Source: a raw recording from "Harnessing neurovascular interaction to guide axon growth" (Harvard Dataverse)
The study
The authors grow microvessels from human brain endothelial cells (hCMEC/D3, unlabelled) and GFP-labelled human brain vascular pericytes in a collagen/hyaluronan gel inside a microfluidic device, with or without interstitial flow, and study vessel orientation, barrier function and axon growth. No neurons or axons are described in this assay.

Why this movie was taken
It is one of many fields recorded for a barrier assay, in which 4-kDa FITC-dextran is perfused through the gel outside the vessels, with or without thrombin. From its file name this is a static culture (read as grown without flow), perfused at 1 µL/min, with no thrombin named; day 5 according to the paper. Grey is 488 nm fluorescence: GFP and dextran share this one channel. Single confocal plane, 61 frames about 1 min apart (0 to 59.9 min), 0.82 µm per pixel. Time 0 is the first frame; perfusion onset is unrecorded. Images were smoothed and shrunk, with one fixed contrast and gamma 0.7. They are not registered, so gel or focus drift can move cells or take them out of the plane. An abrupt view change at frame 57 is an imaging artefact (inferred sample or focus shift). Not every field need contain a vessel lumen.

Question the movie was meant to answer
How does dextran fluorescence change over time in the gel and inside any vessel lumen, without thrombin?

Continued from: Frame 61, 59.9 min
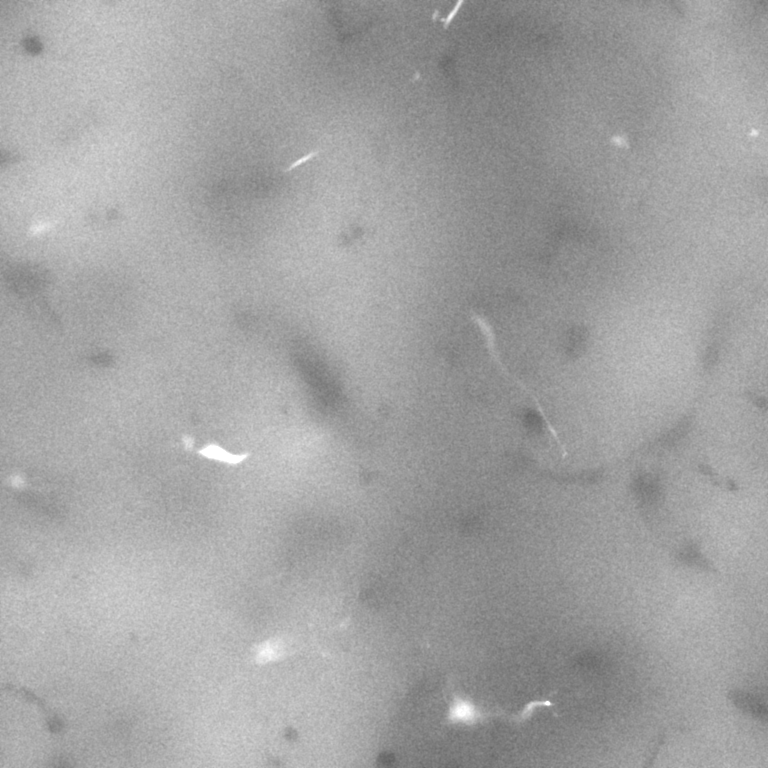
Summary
This gel models the blood-brain barrier in reverse: tracer is supplied outside the vessels, and endothelial junctions should slow its entry into any lumen. At 0.0 min the matrix is nearly dark, so only pericyte GFP shows. Dextran appears at about 3 min on the side away from the forked pericyte and reaches the far side about a minute later. As it arrives, the whole gel shifts by about 8 µm and springs partly back by 5 min, perhaps under the starting perfusion. Loading slows through 22 and 37.9 min but continues until about 46 min, then stops abruptly. A broad central band brightens in proportion, at about two thirds of its flanks. As the matrix fills, unlabelled bodies and thin strands appear as dark shapes and stay darker than the gel by a nearly constant fraction, which suggests that intact membranes exclude tracer. They are probably endothelial cells, some elongated, but none encloses a recognisable lumen. Pericytes show no convincing remodelling, and small changes in their outlines fit focus drift. At 55.9 min the view jumps to another depth, where the gel brightens only slightly to 59.9 min.

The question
The movie answers this partly. Without any thrombin named, dextran fluorescence in the gel rises steeply from about 3 to 14 min, then more slowly (about 15% from 22.0 to 29.9 min, 11% to 37.9 min, 7 to 8% to 45.9 min), and is flat to 54.9 min. The sudden halt, in all regions at once, may mean balance or a change in supply; three other fields of this dataset recorded without thrombin show no such halt, and go on rising or slow smoothly. The dimmer matrix after 55.9 min belongs to a changed depth and cannot be read as washout. The lumen half is not answered: no frame shows a wall enclosing a lumen, so neither filling nor exclusion can be measured. Dark solid cells report membrane exclusion, not junctional tightness. With no lumen and no thrombin treatment in this field, baseline permeability remains untested here.

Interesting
1. A dark shape need not be endothelial. The faint rounded pericyte at 0.0 min lies within a dark zone by 14.0 min. A dim GFP cell could exclude more tracer signal than it emits, or it could lie against an unlabelled cell. Confidence is moderate; separate-colour dextran with CD31 and PDGFRβ staining would distinguish these.

2. The central band keeps a constant fraction of its flanks' signal from 9.0 to 54.9 min and persists at both depths, which argues against late filling. Dense matrix, an out-of-focus cell mass or a device feature could displace tracer or block light. Another static field shows straight, cornered dark bands, which favours a device feature. I am confident it persists, less so of its cause. A z-stack, reflectance imaging of collagen and photobleaching recovery inside and outside the band would test this.

3. The probable endothelial cells form short, interrupted strands with little clear pericyte contact; the slender pericyte at 59.9 min only passes near a dark body. One elongated structure appears at both depths, so strands may run through the gel. This static culture may contain immature cords at day 5, or these planes may miss the vessels. Confidence is low. CD31 and ZO-1 staining through the full depth, compared with flow-grown gels, would tell.

